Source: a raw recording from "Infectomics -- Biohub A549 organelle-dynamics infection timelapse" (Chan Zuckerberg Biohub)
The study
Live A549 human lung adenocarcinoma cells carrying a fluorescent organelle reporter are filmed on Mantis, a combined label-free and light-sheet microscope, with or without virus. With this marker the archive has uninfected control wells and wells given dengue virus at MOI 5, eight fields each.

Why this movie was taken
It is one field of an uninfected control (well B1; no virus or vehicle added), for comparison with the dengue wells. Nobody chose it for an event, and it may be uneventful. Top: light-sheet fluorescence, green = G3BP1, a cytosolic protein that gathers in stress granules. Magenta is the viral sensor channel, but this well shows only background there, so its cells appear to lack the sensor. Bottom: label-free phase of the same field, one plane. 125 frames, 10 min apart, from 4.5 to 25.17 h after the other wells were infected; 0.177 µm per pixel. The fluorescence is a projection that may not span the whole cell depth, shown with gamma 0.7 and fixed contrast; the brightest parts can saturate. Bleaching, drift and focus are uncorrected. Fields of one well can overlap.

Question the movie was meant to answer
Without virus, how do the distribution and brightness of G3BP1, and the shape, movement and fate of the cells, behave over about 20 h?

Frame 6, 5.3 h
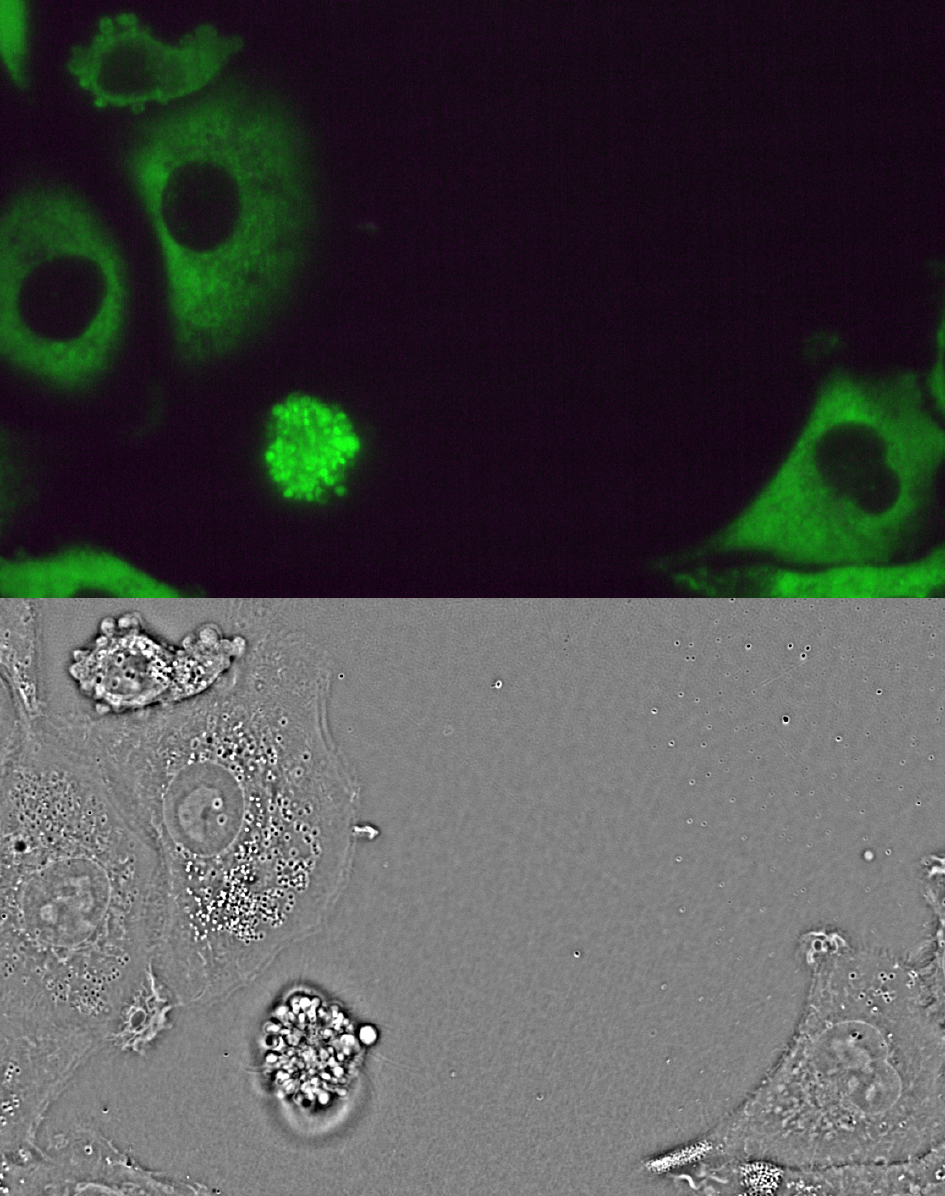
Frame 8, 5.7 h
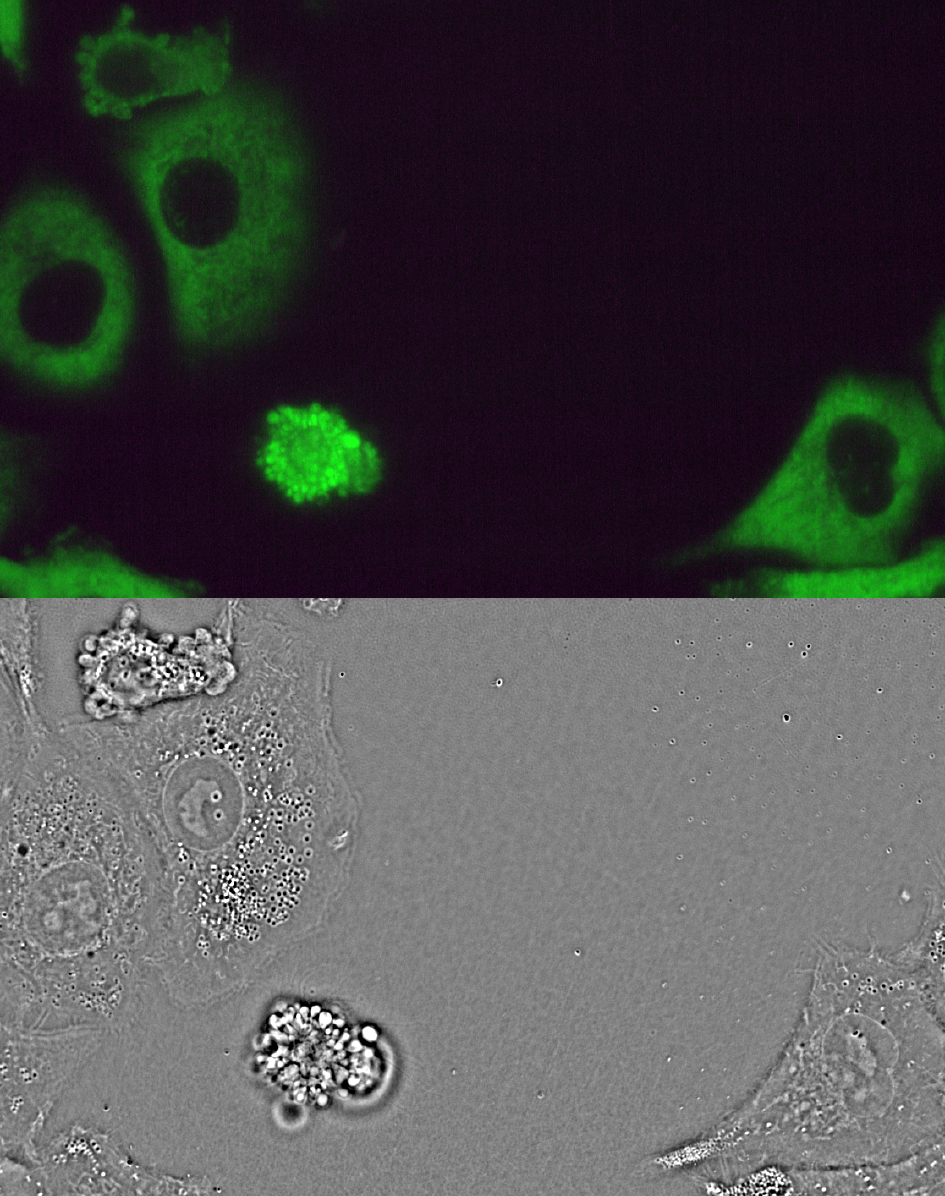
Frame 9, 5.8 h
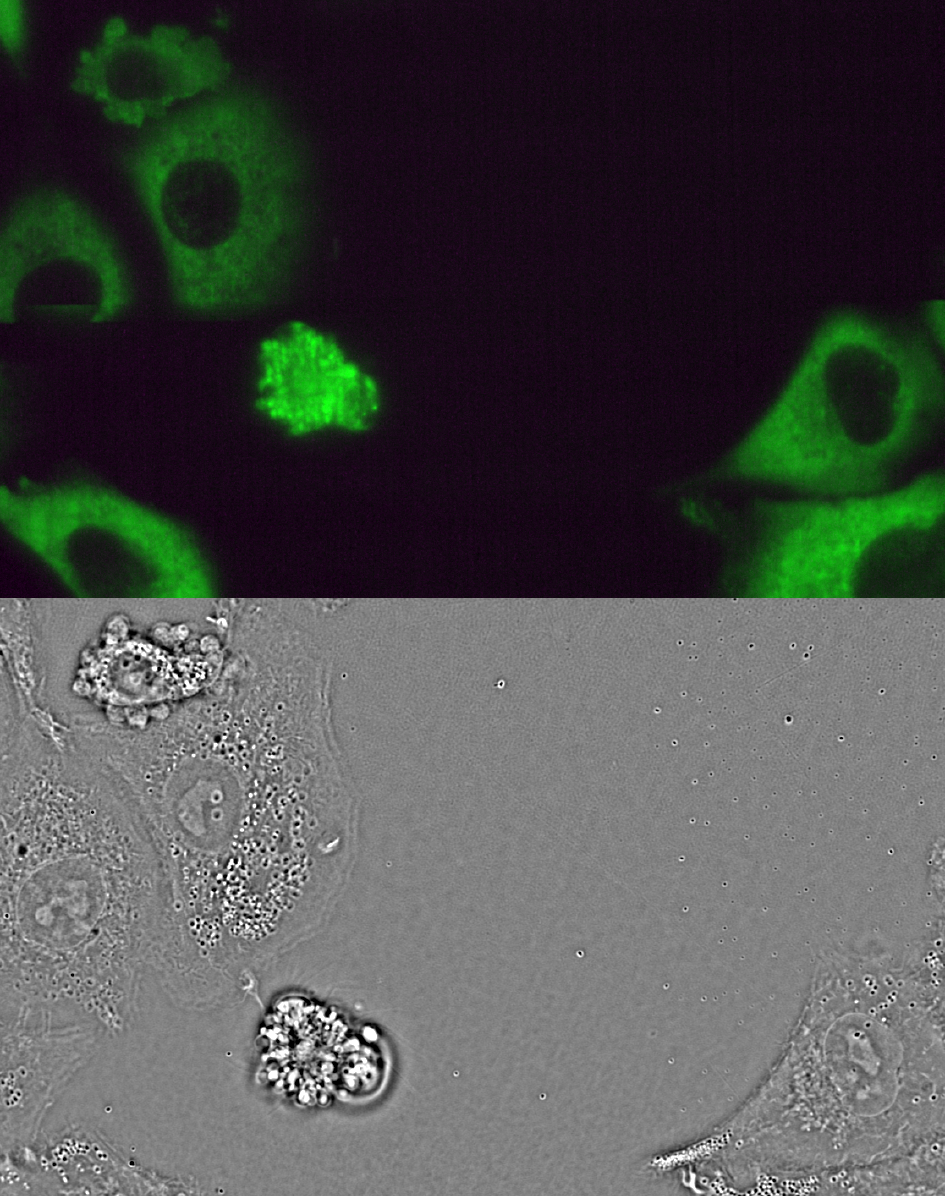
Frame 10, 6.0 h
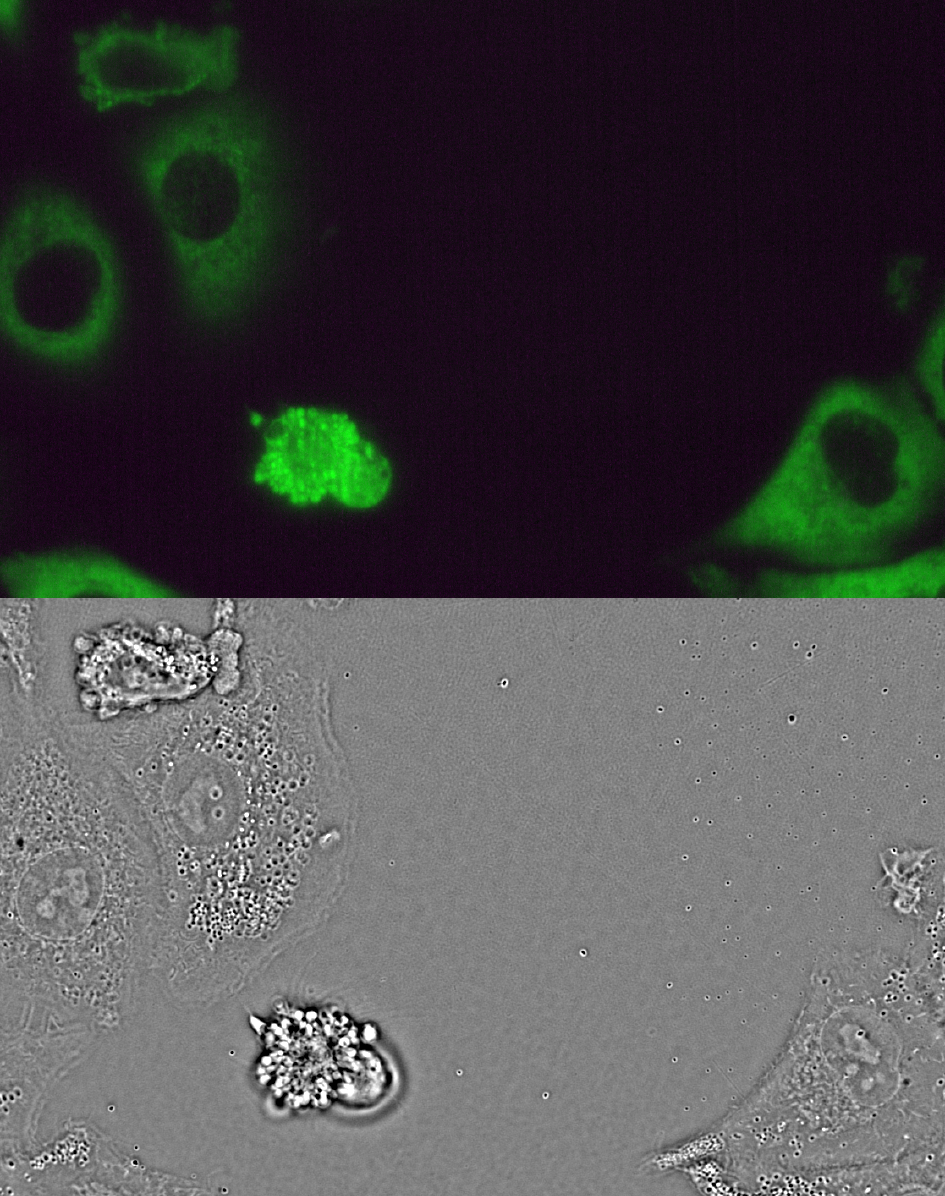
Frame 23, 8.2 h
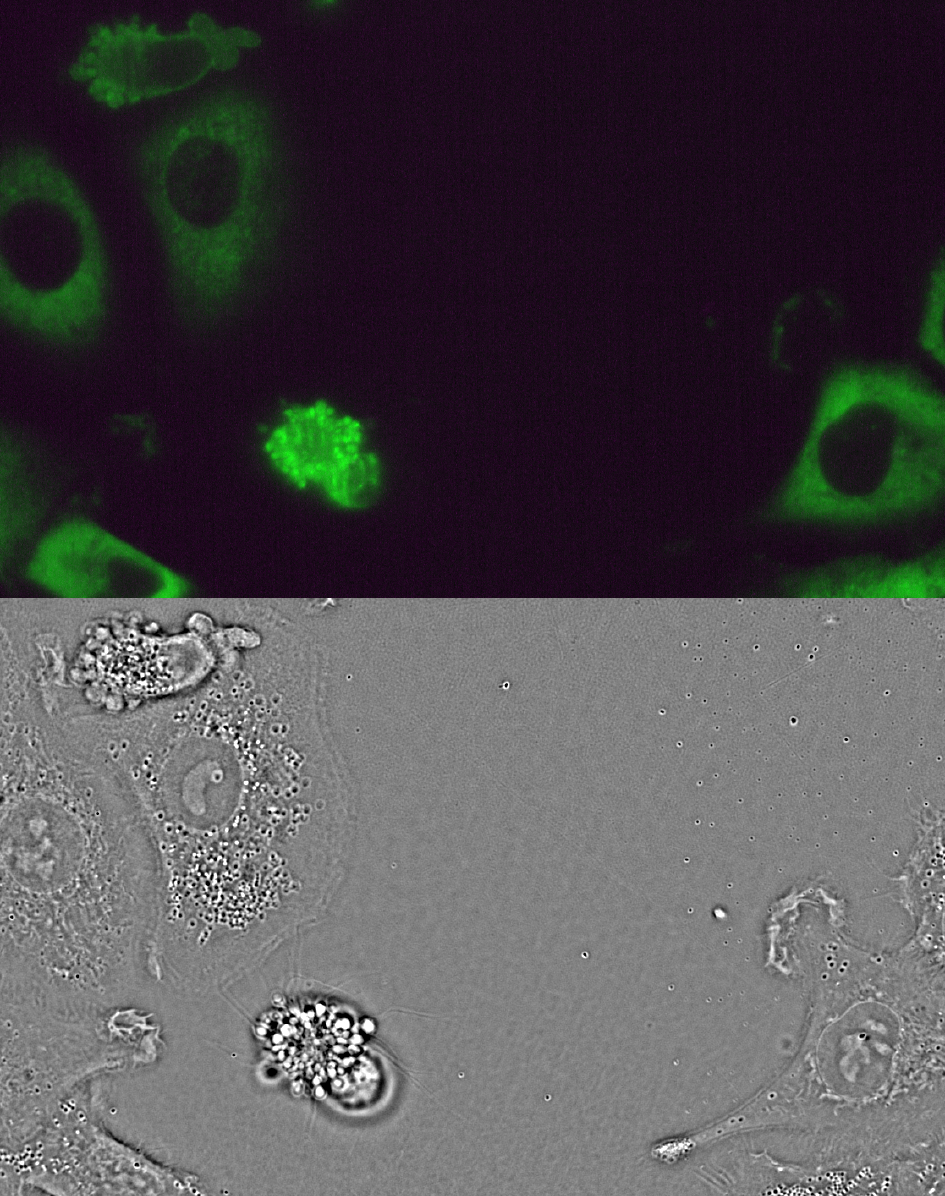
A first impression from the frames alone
The rounded cell's lobe stays on one side of the body for about 11 h instead of circling it. The notes describe a lobe travelling round the body. Across the sheets it is always on the lower or gap-facing side: beneath at 5.3 h, gap-facing and lower at 5.7-8.5 h, and then alternating between upper and lower gap-facing flank at 12.7, 13.3, 13.8, 15.7, 16.2 and 16.8 h. It is never seen on the opposite flank, where small blebs and later the pale bleb sit. Known circus movements of blebbing cells go right round the periphery, and ordinary blebs retract within minutes. A lobe that swings within one arc suggests lasting cortical polarity, with a weak or poorly attached cortex on one side. It may resemble the stable bleb of strongly contractile, weakly adherent cells, but with the body tethered so that it cannot migrate. This is inference. Ten-minute sampling could alias a fast full rotation, and a floppy lobe pushed by medium flow could look the same.

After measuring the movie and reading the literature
Balloon on a rounded cell favours one side
In one rounded, possibly dying lung cancer cell in an uninfected dish, a large balloon-like bulge stayed within about a third of the cell's edge in all 78 pictures taken over nearly 13 hours, before it faded and other bulges grew on the opposite side.

What cannot be tested comes first: the movie has no reporter of cortex, myosin or death and no fast imaging, so any cause of this behaviour is inference, and it concerns one cell.

A rounded cell in an uninfected A549 well already has a grape-like surface of small blebs when filming starts, and then one larger balloon filled with G3BP1. The first reader said that the balloon stays on one side. That holds for most of the film. I read its direction in every frame from 5 to 82: 78 of 78 lie within a 135 degree arc on the right and lower right, facing the gap. Those readings were not blinded, so I fitted two circles to the outline. Fifty frames passed and all 50 lie between -38 and +52 degrees; 28 did not pass and rest on the eye alone. In 44 frames fluorescence, fitted separately, gives the same axis to a median of 4 degrees, against 20 when shuffled. Eleven of 55 fluorescence fits pointed outside the arc; seven are clear swaps of body and lobe, four are unresolved.

The balloon wanders by a median of 10 and up to 48 degrees per 10 minutes, but its spread stops growing after one to two hours. Free rotation would fill the circle, so sampling does not explain the pattern. Short unseen trips remain possible, and a lobe above or below the imaged plane could be missed.

The preference is not permanent. A faint crescent stands at the top in frames 2-3, and after the balloon is drawn in, near frame 82-86, several large bulges appear on the opposite, lower-left flank.

Cells in three other movies, uninfected and dengue, collapse from spread to a similar form within 10-20 minutes and were not seen to respread. This cell ends with static bulges and a separating fragment. I infer apoptosis. The body hardly moves and fibres extend from it. My best explanation, about even odds, is a held, dying cell refilling one bleb in a weak sector of cortex. Obstruction by the neighbour and remnants at its upper left would look similar. Of about seven other rounded blebbing cells seen, two, both in one B3 movie, kept lobes on one side for up to four hours; five did not. Shared flow looks unlikely because lobes point different ways, but I did not track debris.

The record has no paper. The nearest paper that I opened links one-sided blebbing to uneven vimentin; another describes a single stable bleb in cells that also fail to migrate on open dishes, so staying put needs no special tether. What is left as new is a measured arc for one bleb over 12.8 hours in one cell: a modest new case of known behaviour.

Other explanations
1. Stable-bleb-like self-organised polarity (about 15%). For: one large spherical lobe; such cells do not migrate on unconfined adhesive dishes, so lack of migration is not evidence against. Against: many small blebs remain, the axis swings up to 48 deg in 10 min. Not testable here.
2. Full rotation aliased by 10-min sampling (about 3%). Against: 78/78 frames in a 135 deg arc, lag-1 autocorrelation 0.72; free rotation would fill the circle unless locked to the frame interval. Brief excursions or fast back-and-forth swings remain possible.
3. Far-side lobe missed above or below the single phase plane (about 7%). For: lobe faint or out of focus in frames 5-6 and 39-41. Against: fluorescence gives the same axis in 44 frames. That projection may not span the cell, so not excluded.
4. Medium flow, gravity or stage motion (about 10%). Against: the second rounded cell in the field has its protrusion on the right early but later blebs all round; lobes elsewhere point left or down. Loose debris was not tracked.
5. Physical obstruction by the neighbour or stuck remnants at upper left (about 15%): compatible with the same data; the large neighbour lies upper left.

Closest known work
Nearest opened: PMC10778383 (passages): HT1080 cells with blebbing polarised to the side poor in vimentin filaments. Same: blebs biased to one side. Differs: drug-treated live cells, many blebs, vimentin imaged. Left as new: only the measured angular range of one lobe over 12.8 h in one cell.
PMC4328143 (passages opened): stable-bleb zebrafish progenitors, one lasting spherical front, non-motile on unconfined adhesive 2D substrates. Differs: invariant pear shape, healthy embryonic cells.
PMC4522647 (passages opened): one very large leader bleb in confined melanoma cells. Differs: confined, migrating.
PMC9337749 (passages opened): review; weak membrane-cortex linkage biases bleb sites.
PMC6414319 (passages opened): dynamic and apoptotic blebs in stem cells form in 7-8 s on average. Differs: no angular measurement in what I read.
PMC4807848 (abstract only): rounding stores excess surface in bleb-like protrusions.
PMC12401683 (abstract only): apoptotic disassembly into large vesicles.
Two circus-movement searches gave no direct hit, so the reader's statement about circus movements was not checked in print.

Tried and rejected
- Radial outline from a texture centre and fixed circle with residual area: centre unreliable or outline joined to the neighbour; replaced by the two-circle fit.
- Cell death from G3BP1 loss: summed signal falls about 80% (5861 to 1132), but saturation at the start, bleaching, focus and a reference region that falls about 43% make this uninformative.
- Display artefacts: gamma, contrast and projection cannot set the direction, because phase (one plane) and fluorescence (projection) agree; stage jitter moves body and lobe together. One fluorescence frame (frame 9) is shifted and spliced; its phase image is not visibly affected. A single plane and a partial projection could hide a lobe lying above or below.
- Stills alone could have suggested the pattern; all 78 frames keep it.
- Not run: debris tracking for flow; angles in other cells; blinded scoring.
- field_B_1_001000 and field_B_3_001000: no long-lived lobe in the frames viewed.

